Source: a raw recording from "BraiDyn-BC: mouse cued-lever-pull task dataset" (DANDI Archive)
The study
The archive links wide-field calcium imaging of mouse cortex to behaviour over 15 training sessions, in which 25 water-restricted, head-fixed mice learned to pull a lever with the right forelimb within 1 s of a tone and hold it for water.

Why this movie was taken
It is one excerpt of many, not chosen for its content: training day 7, awake female VG1-GC#87 (VGluT1-Cre::Ai162, 100 days old). GCaMP6s in excitatory neurons reports population calcium, not single cells, through the intact skull. Olfactory bulbs are at the top, visual cortex at the bottom, left hemisphere on the left. Left panel: blue-excited fluorescence, fixed contrast. Right panel: blue minus violet dF/F against each pixel's 25th percentile in this clip, -9.3% (black) to +22.7% (white), so grey levels are relative to this clip; some blood-flow signal remains on vessels. The clip runs 0 to 59.4 s, 199 frames about 0.3 s apart, each averaging 9 raw frames, which blurs fast events. Tones (0.2 s) at 3.8, 20.8 and 42.5 s, each followed by a successful pull; water at 4.1, 21.0 and 42.9 s. Lever pulls and licks also occur between trials. Spatial scale not recorded.

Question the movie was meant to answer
How, if at all, does activity across dorsal cortex vary with the tone, lever pulls, licking and body movement?

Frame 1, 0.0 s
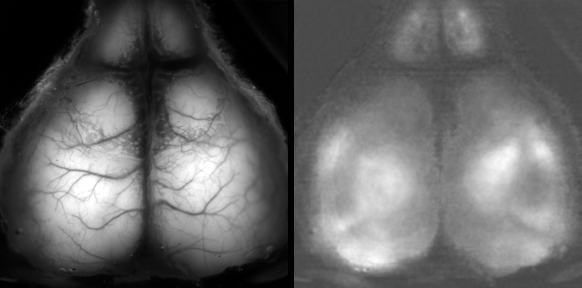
The dorsal cortex of an awake mouse is already active before the first tone. Its excitatory neurons carry GCaMP6s, which brightens when spiking and synaptic input raise calcium, so each patch pools many cell bodies, dendrites and axons. GCaMP6s decays over hundreds of milliseconds or more, so signal can outlast the spikes behind it. The raw fluorescence shows both hemispheres and olfactory bulbs, crossed by light-absorbing vessels and divided by the midline sinus.

In other mouse work, frontal motor areas help plan and drive forelimb and tongue movements, somatosensory areas receive touch and limb feedback, and posterior areas process vision; callosal fibres and shared arousal inputs couple the hemispheres. The experiment asks how these areas engage as a tone prompts a right-forelimb pull, water and licking. Right-limb control should favour the left hemisphere, whereas licking and arousal should be more bilateral.

Now, calcium is raised in paired central patches, probably limb and trunk somatosensory cortex, in lateral strips, in posterior, probably visual cortex (more on the left), and in both bulbs. Frontal cortex is quieter. The lever record shows the mouse pulling at this moment, 3.8 s before the tone and with no lick, so limb and body feedback from a self-initiated pull probably contributes to this pattern.

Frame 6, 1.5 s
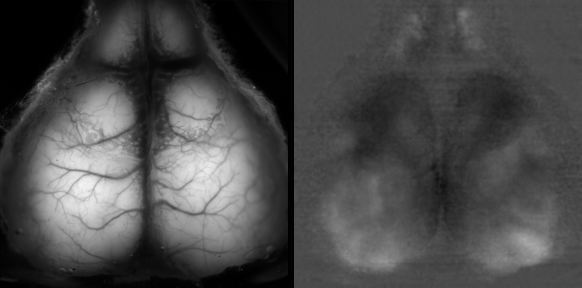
The cortex is losing excitatory activity across both hemispheres, more than 2 s before the tone, so the tone cannot be the cause. The decline is staggered: frontal calcium is already falling by 0.6 s, while visual cortex keeps rising until about 0.9 s, mainly on the right, which removes its initial left bias. Central somatosensory and lateral areas then collapse together between 0.9 and 1.5 s, and the bulbs fade from 0.9 s. By 1.5 s anterolateral frontal cortex and midline, probably retrosplenial, cortex sit below their clip baseline, leaving a residue in visual cortex, now slightly stronger on the right.

Because GCaMP6s decays slowly, so steep a drop implies that population firing fell sharply. The bilateral symmetry suggests loss of a shared drive. The lever was released at 0.4 s, and no pull or lick follows in this interval, so the end of the movement bout is the likeliest reason; a dip in arousal could accompany it. The front-to-back order need not be a travelling wave, and dark traces along vessels and the sinus suggest that blood-flow changes contribute, especially near the midline.

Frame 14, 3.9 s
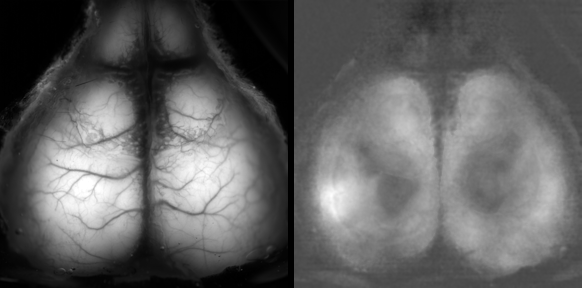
Excitatory networks rebound across both hemispheres, largely before the 3.8 s tone could have driven them. Suppression first spreads at 1.8 s into lateral and midline cortex, sparing visual cortex. By 2.4 s frontal cortex and the lateral strips have recovered together, while the bulbs fall below baseline. That wave wanes by 3.0 s, leaving central somatosensory patches depressed, and lowest at 3.3 s. A second rise by 3.6 s engages frontal, midline and posterior cortex, while a left posterolateral focus stands out.

The mouse is nearly still here: no pull or lick is recorded after 0.4 s, and body movement from 2 to 4 s is about a third of the session average. Quiet central cortex therefore fits missing limb and trunk feedback, and frontal recruitment fits preparation, arousal or withheld movement better than overt action; whisking is not recorded. In other work, mice also moved less before self-initiated lever pulls [PMC9671502]. The left focus, near barrel or auditory cortex, strengthens further by 3.9 s and has only a weaker right-hand counterpart, so right-sided whisker input is possible. Because it preceded the tone, it cannot simply be called an auditory response, though frame averaging could mix some early tone-evoked activity into its final rise. The central patches are meanwhile recovering.

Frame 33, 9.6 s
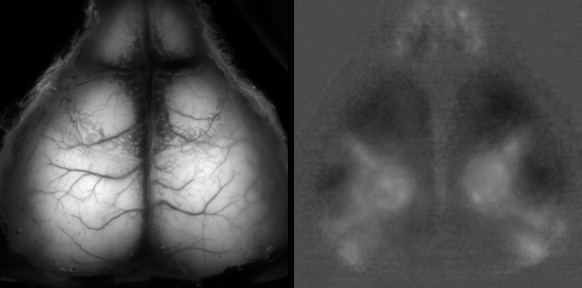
Cortical activity shifts from frontal and lateral networks to central somatosensory cortex as the mouse pulls and licks. The lever record starts at 4.0 s and runs to 8.7 s, well past the water, with licks at 4.0-6.0 and 7.2-7.5 s. By 4.8 s both previously depressed central patches are active while frontal cortex remains raised, and the left posterolateral focus has faded, so that response was brief. A sharp spot marks the left patch's anterolateral edge, probably forelimb cortex, but the broader right counterpart is equally strong and exceeds it by 5.4 s, so the right-limb pull leaves no clear left bias. Persistence to 6.6 s fits the continued pulling. The sinus brightens strongly as pulling and licking start, more likely through blood flow or brain motion than firing.

Frontal calcium falls by 5.7 s as the central patches and bulbs strengthen; the bulbs may be following sniffing. Without another tone, lateral cortex rises again by 7.2 s, with the second licks, and peaks at 8.4-8.7 s in anterolateral foci, probably mouth or face cortex, when no lick contact is recorded. Within a second of lever release, by 9.6 s, frontal and lateral territories drop below baseline, leaving weaker central and posterolateral activity. The sequence thus tracks a long pulling bout that started with the trial.

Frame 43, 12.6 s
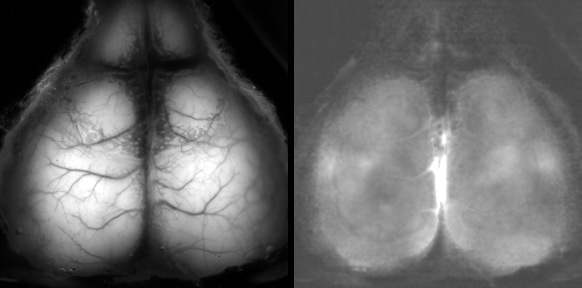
Without a tone, the dorsal cortex passes from central somatosensory activity through suppression to near-global activation, as the mouse starts pulling and licking by itself. Frontal cortex recovers by 10.2 s, during a brief pull at 9.9-10.2 s, while the central patches stay active to 10.5 s. Those patches then collapse by 11.1 s, leaving mainly right visual cortex and a faint left posterolateral focus, and by 11.7 s central and lateral somatosensory cortex and the bulbs are below baseline. Medial frontal cortex is already rising by then, before the next recorded pull. By 12.0 s the rise forms a continuous medial band into probable retrosplenial cortex, and by 12.6 s it fills both hemispheres, including the suppressed territories, with paired lateral foci.

Pulling and licking are both recorded from 12.1 s, so the medial-first rise begins just before movement and becomes global with it, fitting shared motor drive or arousal; the lateral foci perhaps carry tongue or face input. The sagittal sinus, which contains no neurons, brightens at 10.2 s, fades, and saturates by 12.3 s, each time with a pull. Brain motion or changing venous blood volume therefore probably inflates the medial signal and perhaps part of the global rise, but neither readily explains the lateral foci.

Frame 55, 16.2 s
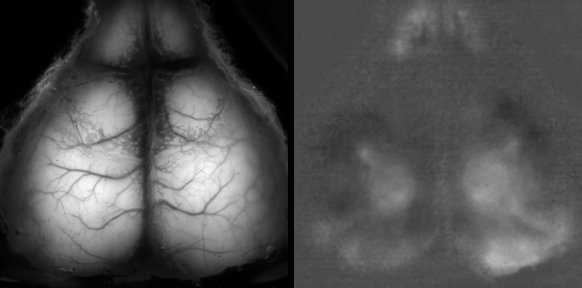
Activity again passes from a near-global state into central somatosensory cortex, this time during a self-initiated pulling bout with no tone or water. Lever pulling continues to 15.3 s and body movement reaches twice the session average between 14 and 16 s. Frontal calcium wanes from 13.2 s as the paired lateral foci sharpen, then those foci merge into weaker surroundings by 13.8 s, after licking stops at 13.3 s, as expected if they carry mouth or face activity. The central patches, relatively quiet at 12.6 s, fill in and plateau around 14-15 s with posterolateral arms, first stronger on the left, that curve around a dimmer pocket, probably barrel cortex. Both bulbs rise alongside, perhaps with sniffing. By 15.6 s, just after release, anterolateral frontal cortex is at or below baseline; by 16.2 s the patches and bulbs are fading, leaving a small left focus near presumed forelimb cortex and strong right visual cortex.

The resemblance to the sequence after the first reward shows that pulling organises it without tone or water, with limb and trunk feedback probably outlasting frontal drive. The sinus dims by 13.8 s while the patches grow, then brightens again at 15.0 s, so its motion or blood signal does not explain them.

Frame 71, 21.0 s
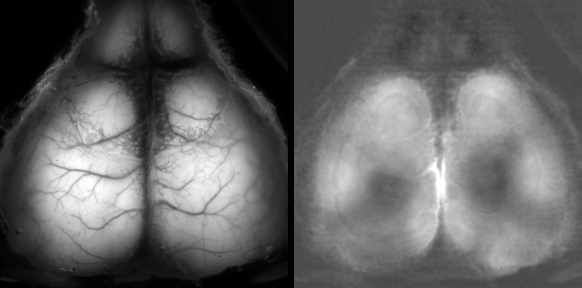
The cortex enters the second trial with frontal cortex active and central somatosensory cortex suppressed, as before the first tone. A brief bilateral rise at 17.1 s accompanies a single short pull and fades by 17.7 s, leaving mainly the right central patch. The frontal poles and visual cortex recover by 18.6 s. Both central patches are below baseline by 19.5 s and deeper by 20.1 s, when posterior cortex has also fallen, while frontal activity persists. This is a still state: no pull or lick is recorded after 17.0 s, and body movement between 18 and 20 s is half the session average. A similar central collapse at 11.1-11.7 s came before a pull with no tone, so it precedes action rather than marking a trial. The left posterolateral focus returns by 19.5 s, over 1 s before the tone, further weakening an auditory explanation.

The frontal and lateral rise already steepens at 20.4 s, before the 20.8 s tone. By 21.0 s calcium is high across frontal, lateral, midline and visual cortex, while the central patches recover only to near baseline. Tone, pull and water then fall too close together to separate. The frontal rise is bilateral, suggesting shared arousal or preparation beyond right-limb control. The sinus saturates as pulling and licking begin at 21.0 s, again implying motion or blood-volume contamination near the midline.

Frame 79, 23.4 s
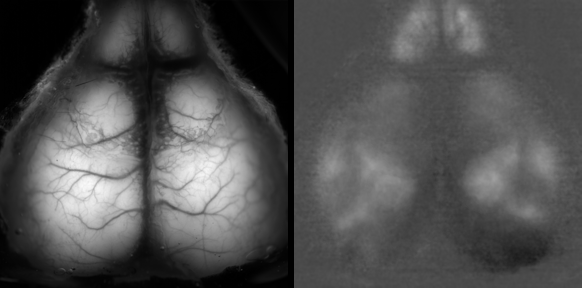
Central somatosensory cortex takes over from the near-global activation after the second reward, much as after the first, while the mouse keeps pulling the lever and licks until 22.5 s. At 21.3 s frontal and lateral calcium is still high and the central patches are refilling. By 21.9 s, 0.9 s after water, the brightest site is the anterolateral part of the left patch, probably forelimb cortex, with a weaker right counterpart (about 22% against 17%). This left bias fits right-limb feedback from pulling or holding, though the first trial showed none. It eases from 22.2 s and the forelimb signal is well down by 22.8 s, although pulling continues. The more medial patches, probably hindlimb and trunk cortex, stay strong longer on both sides, suggesting bracing or body movement. The sinus has already lost its brightness by 21.9 s, so its artefact does not explain these patches.

Both bulbs rise from 22.2 s and outlast the frontal decline, again perhaps through sniffing. Posterolateral arms sharpen by 22.5 s, then somatosensory activity wanes. Right visual cortex drops abruptly below baseline by 23.4 s, far more than the left, so its cause is probably partly local; visual input is unknown.

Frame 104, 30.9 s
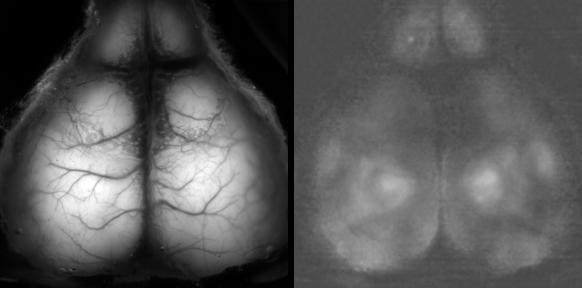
Central somatosensory cortex keeps cycling between strong activity and suppression with no tone or water, following the lever. Pulling continues from the trial until 28.0 s. Frontal and medial cortex fall below baseline by 24.6 s, leaving the central patches and their posterolateral arms. Activity then narrows to paired medial foci, probably hindlimb and trunk cortex, at 25.8 s. By 27.0 s the arms nearly encircle dimmer, probably barrel, cortex, and visual cortex has recovered, more on the left. The central foci peak near 28.2 s, as the lever is released, suggesting bracing or body movement; by 28.8 s right frontal cortex and parts of lateral cortex are already low.

Central and lateral somatosensory cortex then collapse far below baseline by 29.4 s, and medial frontal cortex rises slightly by 29.7 s as the bulbs lose their signal. Firing probably fell sharply when pulling stopped. Delayed blood inflow may deepen the loss, but the darkest zones lie anterolateral to the former peaks, so it is unlikely to be the whole cause. A new self-initiated pull with licking starts at 29.8 s: activity becomes near-global at 30.0-30.3 s with a saturated sinus, then settles by 30.9 s into central foci, lateral foci and bulbs. Central suppression therefore marks the gap between bouts rather than waiting for a trial.

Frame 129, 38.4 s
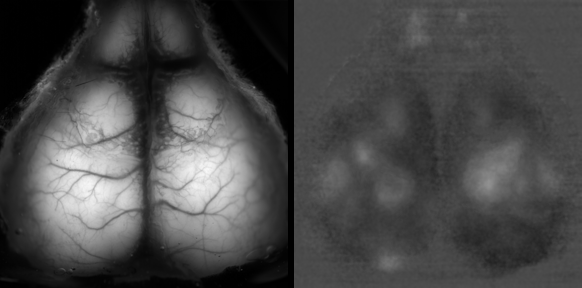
With no tone or water, the cortex swings through both of its recurring states as pulling stops, pauses and restarts. By 32.1 s, late in the pull that began at 29.8 s, anterolateral frontal and lateral cortex are below baseline, and lower still at 32.4 s, while the central somatosensory patches, stronger on the right, and the bulbs stay active. After release at 32.8 s the patches wane and visual cortex drops, more on the right. By 34.8 s the pattern has inverted: frontal, lateral and probable retrosplenial cortex are raised and the bulbs low, and by 35.7 s the central patches are 7-9% below baseline. The mouse is almost still, with body movement from 34 to 36 s at 0.4 of the session average and no pull or lick until 35.9 s. The sinus is dark then and saturates only at 36.0 s, as a self-initiated pull and licks begin, so its artefact does not create this state, though it may inflate the later frontal rise.

Frontal calcium is lost by 37.2 s, as the lever is released, and central foci re-emerge by 38.4 s: a broad right patch, but separate left spots in probable forelimb and hindlimb cortex. No pull or lick is recorded between 37.3 and 38.4 s, so these foci probably reflect other limb or body movement. The alternation, over 6 s before the next tone, follows self-paced action.

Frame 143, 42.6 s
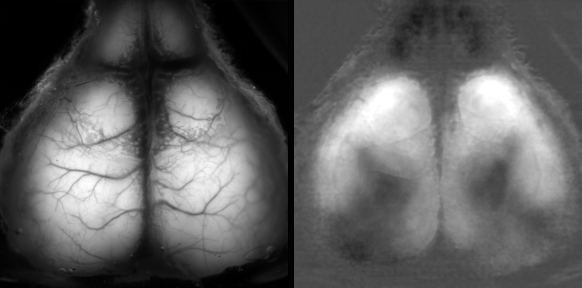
The cortex enters the third trial in the same frontal-on, central-off state that preceded the other two, and it gets there before the 42.5 s tone. Central somatosensory activity peaks near 39.3 s, mainly on the right, shortly after a brief pull at 38.8 s, then gives way by 39.9 s to weak frontal and posterolateral activity. Excitatory activity then collapses across most of both hemispheres by 40.5 s. Frontal cortex rebounds first, from 40.8 s, with another brief left posterolateral focus by 41.1 s that again precedes the tone. By 42.0 s activity extends into both lateral strips and frontal calcium surges to about twice its earlier level, while central, visual and bulb signals are low.

Body movement between 40 and 42 s is only 0.2 of the session average, with no pull or lick, so this state fits preparation or rising arousal in a still animal better than overt orofacial movement, and its near symmetry argues against right-limb control alone. The same pattern at 34.8 s led to a pull without a tone, so it does not by itself signal a trial. By 42.6 s midline and right visual cortex join and the central patches partly recover, as licking begins and with perhaps some early tone or pull response. The sinus stays dim, so its artefact does not explain the frontal rise.

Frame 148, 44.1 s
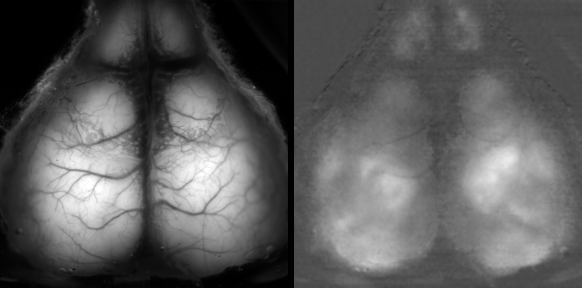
The third reward is again followed by a handover from frontal to central somatosensory cortex while the mouse pulls and licks, but the forelimb bias is reversed. By 42.9 s, as water arrives, the suppressed central patches and left visual cortex have refilled, making activity near-global while frontal calcium is already falling. Paired foci in probable forelimb cortex appear by 43.5 s, brighter on the right (about 22% against 18%), then broaden medially into probable hindlimb and trunk cortex by 44.1 s.

Right-limb feedback should favour the left hemisphere, so this trial weakens the reading of the second trial's left bias as a signature of the pull. Left-forelimb bracing or whole-body movement is a better guess for the right-sided strength. The consistent feature across the three trials is the bilateral sequence, which also runs when the mouse pulls without a tone or water.

Visual cortex stays active on both sides, and the bulbs rise only from 43.8 s, again perhaps with sniffing. The sinus saturates at 42.9-43.2 s, as pulling and licking begin, and is dark by 43.8 s while the patches persist, so its motion or blood signal does not explain them.

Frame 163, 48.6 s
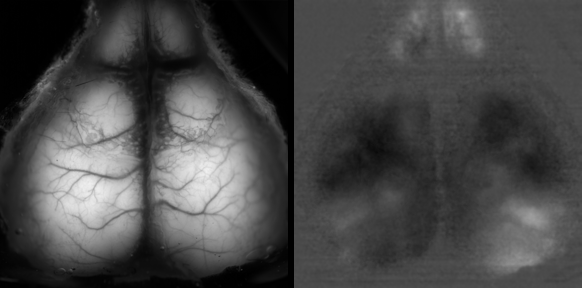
Central somatosensory cortex again outlasts frontal activity after reward, then the whole state collapses when the lever is released. Pulling continues until 47.8 s, and body movement from 46 to 48 s is twice the session average. Frontal calcium reaches baseline by 45.0 s while the patches, their posterolateral arms and the bulbs stay active. Right visual cortex falls well below baseline by 46.2 s, the left much less, repeating the asymmetry seen after the second reward; it also occurred at 33.6-34.2 s without one, so reward is not required. The diffuse rise at 47.1 s comes with bright sinus and cortical edges, and is probably largely motion or blood signal.

By 48.0 s, paired anterolateral foci, probably forelimb or mouth cortex, join the patches and arms to ring dimmer, probably barrel, cortex. No lick contact is recorded after 45.9 s, so forelimb pulling or other body movement is the likelier source. Within 0.6 s, these sites and adjoining frontal cortex drop far below baseline, more on the left, much as at 29.4 s after an earlier release. Firing probably fell sharply, with possible blood-flow deepening. Right visual cortex rises meanwhile, so no uniform artefact explains both changes.

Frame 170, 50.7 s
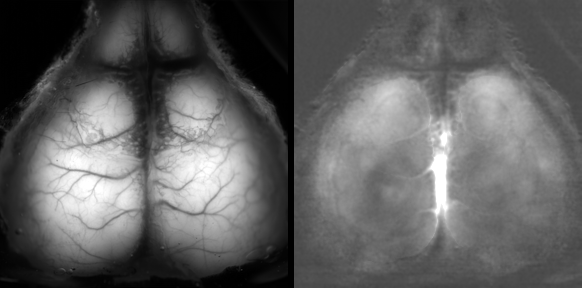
Excitatory networks fire a brief, near-symmetric burst out of the collapse, fall quiet more widely, then recover front to back as a self-initiated pull begins, with no tone or water. At 48.9 s calcium jumps in paired frontal foci and both lateral strips, while presumed forelimb somatosensory cortex stays suppressed. No pull or lick is recorded between 47.8 and 50.4 s, so neither drives the burst; linked motor and probable barrel cortex could do this at the onset of whisking or other face movement, which was not recorded. The burst has roughly halved by 49.2 s and is gone by 49.5 s, fast for GCaMP6s decay alone, so blood signal or motion may shape its fall.

By 49.8 s central and lateral cortex are deeply below baseline. The anterolateral frontal poles recover first, at 50.1 s, while visual cortex darkens on both sides; activity then spreads medially and, by 50.7 s, across both hemispheres, strongest frontally, while the bulbs stay low. Pulling starts at 50.4 s and licking at 50.6 s, so the frontal poles lead the movement and the global rise comes with it. The sinus and vessel edges brighten at the same moment, so motion or blood volume probably inflates the diffuse part.

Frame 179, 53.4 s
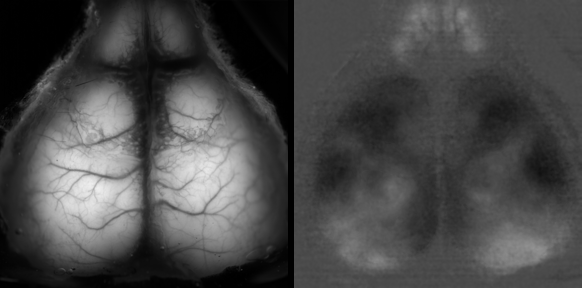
Central somatosensory cortex takes over from the frontal burst during a self-initiated pull, repeating the post-reward sequence with no tone or water. By 51.0 s, as the central patches refill, a compact focus appears in left, probably forelimb, cortex, facing a broader, equally strong streak on the right. The left focus sharpens by 51.6 s, then fades by 52.2 s as calcium shifts into probable hindlimb and trunk cortex and the posterolateral arms. The lever is pulled from 50.4 to 52.4 s, with licks until 51.6 s, so limb feedback followed by bracing or body movement could produce this order, although the sides are nearly matched despite the one-armed pull. The sinus has lost its saturation by 51.6 s while the patches persist, so its artefact does not explain them.

The bulbs rise from 51.6 s as frontal calcium wanes, again perhaps with sniffing. Frontal cortex is below baseline by 52.8 s, just after release. By 53.4 s lateral, probably barrel or face, cortex is also suppressed and the central patches have largely faded, while visual cortex stays active, first more focally on the left, then more broadly on the right. This staggered shutdown follows the end of pulling, perhaps with falling arousal.

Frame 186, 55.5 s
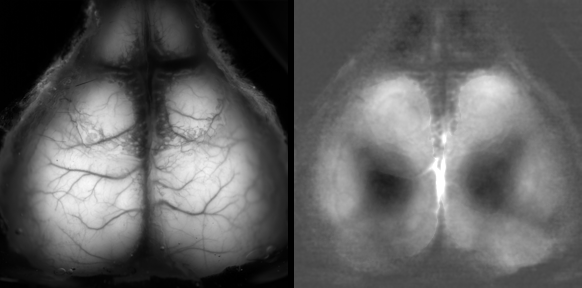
Excitatory networks fall far below baseline, then reassemble into the frontal-on, central-off state in a still animal, with no tone or water. The decline under way at 53.4 s deepens within 0.6 s, as central and lateral cortex fall far below baseline and visual cortex and the bulbs lose their signal. Medial frontal cortex is least affected. By 54.6 s frontal cortex and both lateral strips, probably barrel or face cortex, are strongly active, while the central patches stay suppressed. No pull or lick is recorded between 52.4 and 55.5 s, and body movement from 54 to 56 s is only 0.3 of the session average, so the switch fits preparation or rising arousal with little limb or trunk feedback; whisking was not recorded. A posterolateral focus is again stronger on the left, here without any tone. Right visual cortex also recovers, while the left lags until 55.5 s.

The state holds to 55.2 s with a dim sinus, so the sinus artefact does not create it. The sinus then saturates at 55.5 s as posterior midline calcium rises and the mouse begins to pull and lick. The same order, frontal recruitment first and then sinus brightening at pull onset, occurred at 4.0, 21.0, 36.0 and 42.8 s, so frontal activity here precedes recorded movement, as preparation would.

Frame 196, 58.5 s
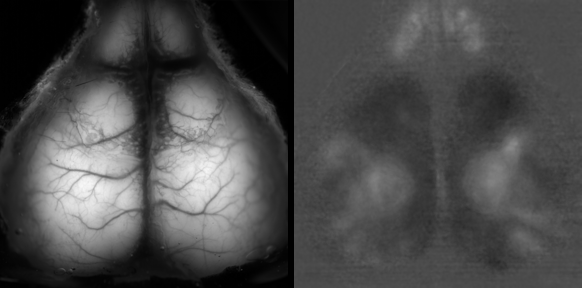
Central somatosensory cortex again takes over from frontal cortex, during a self-initiated pull with no tone or water. The lever is pulled until 57.4 s, with licks to 56.8 s, and body movement from 56 to 58 s is twice the session average. By 56.1 s the suppressed patches have refilled, making a moderate near-global state with lateral foci, probably whisker or face cortex. As frontal calcium wanes, a small left focus appears at 56.4 s in probable forelimb cortex, and by 57.0 s the left patch, posterolateral arm and visual cortex lead. Right forelimb cortex exceeds the left by 57.3 s and the right patch matches the left by 57.9 s, as arms on both sides curve around dimmer, probably barrel, cortex. Right-limb feedback followed by wider body movement could give this order, but the third trial's reversed bias urges caution.

The bulbs rise as frontal cortex falls, peak near 57.9-58.2 s, and partly persist at 58.5 s, when frontal cortex is below baseline and the patches are fading after release. The sinus brightens again at 57.6 s with frontal cortex already low, so it follows the pull and body movement rather than frontal firing.

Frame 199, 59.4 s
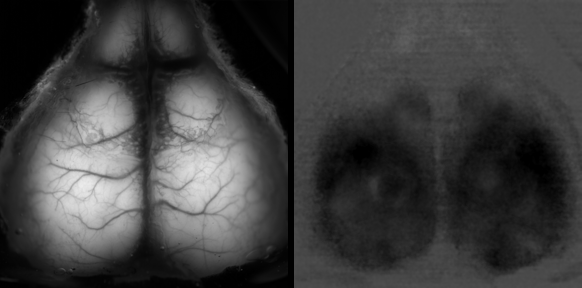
Excitatory activity collapses across nearly the whole dorsal cortex, between one and two seconds after the lever is released at 57.4 s. Anterolateral frontal and lateral, probably mouth and barrel, cortex falls first, far below baseline by 58.8 s. The central patches shrink to a left crescent and a weaker right focus, while paired visual foci hold until 59.1 s and are lost by 59.4 s as the bulbs fade to near baseline. This staggered loss probably reflects the end of the movement bout, with delayed blood inflow perhaps deepening it. The sinus falls less than central and lateral cortex, which argues against a wholly uniform artefact.

The frontal poles are already returning toward baseline at 59.4 s while central and lateral cortex stays dark, as in the recoveries at 40.8 and 50.1 s. Across the clip, this frontal-to-central cycle accompanies all eight lever-pulling bouts longer than a second, only three of them cued. Self-paced action therefore explains it better than the tone: frontal activity leads or accompanies pull onset, and central activity tracks body movement.

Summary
Dorsal cortex alternates between two broadly bilateral states, reported by population calcium in excitatory neurons, and the alternation follows the mouse's own lever pulling. When it is still, frontal and lateral networks are active while central, probably limb and trunk, somatosensory cortex is suppressed (3.3, 19.5-20.1, 35.4, 42.0, 54.6 s). When it pulls and moves, central cortex and its posterolateral arms dominate as frontal calcium falls (14.4, 22.2, 28.2, 52.2, 57.9 s), often with the olfactory bulbs. Near-global activation links the states at the start of a bout (12.6, 21.0, 30.3, 42.9, 56.1 s), and widespread collapse usually follows lever release within 1-2 s (29.4, 48.6, 53.4-54.0, 59.4 s). Callosal coupling and shared arousal or motor drive probably keep the hemispheres together, while limb and body feedback probably sustains the central phase. The sinus brightens at the start of every long bout without any in-plane shift of the motion-corrected image, so venous blood volume or out-of-plane motion probably adds to diffuse rises. In other work even activity-independent GFP brightens at locomotion onset because of blood-flow changes [PMC12119086]. This does not explain the focal patches.

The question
Largely, but by correlation from one clip. Central somatosensory calcium tracks body movement (rank correlation 0.86 across 2-s bins), as do the bulbs (0.81); frontal minus central calcium falls with it (-0.80). The five stillest bins, at 0.2-0.5 of the session average, are those with frontal cortex raised and central cortex low; they precede the three tones and two uncued pulls (36.0, 55.5 s). Frontal cortex is already raised half a second before five of eight long pulling bouts, peaks around their onset, and follows licking better than body movement. Pulling, licking and movement overlap, so these links are not fully separable. No distinct tone response can be isolated, since frontal activity starts before each tone and 0.3 s averaging blends tone, pull and water. The same cycle accompanies five uncued bouts, which favours self-paced action. Right-limb pulling gives no stable left bias: forelimb cortex is left-biased in trial 2, right-biased in trial 3 and near balance in trial 1. In another session of this mouse frontal cortex again rose before pulls, but central activity did not track body movement; in another mouse frontal cortex rose mainly after pull onset, so the link need not generalise.

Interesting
1. A left posterolateral focus, near barrel or auditory cortex, appears before all three tones (3.6, 19.5, 41.1 s), but also faintly at 11.1 s and clearly at 54.6 s before uncued pulls. It may belong to preparing an action, or to right-whisker input, rather than to tone anticipation. Confidence is low. Align many pulls to whisker video, map both areas, and vary the tone delay.

2. The olfactory bulbs rise as frontal cortex falls and central cortex fills (14.4, 22.2, 51.6, 57.6 s), lagging central cortex by about 0.3 s and following body movement but not licking. Sniffing or arousal-linked input to bulb output neurons could explain this. I am fairly confident of the association but not its cause. Record respiration during imaging, then block the nostrils.

3. Visual cortex switches sides with behaviour. During all eight long pulling bouts the right is lower than the left on average, clearly so at 23.4 and 46.2 s, whereas before six of them the left is lower (11.4, 54.6 s). Eye movement, unequal visual input, or a local vascular effect tied to posture could do this. I am fairly confident of the switch but not its cause. Track both eyes, repeat in darkness, and compare the violet channel and a calcium-insensitive control mouse.

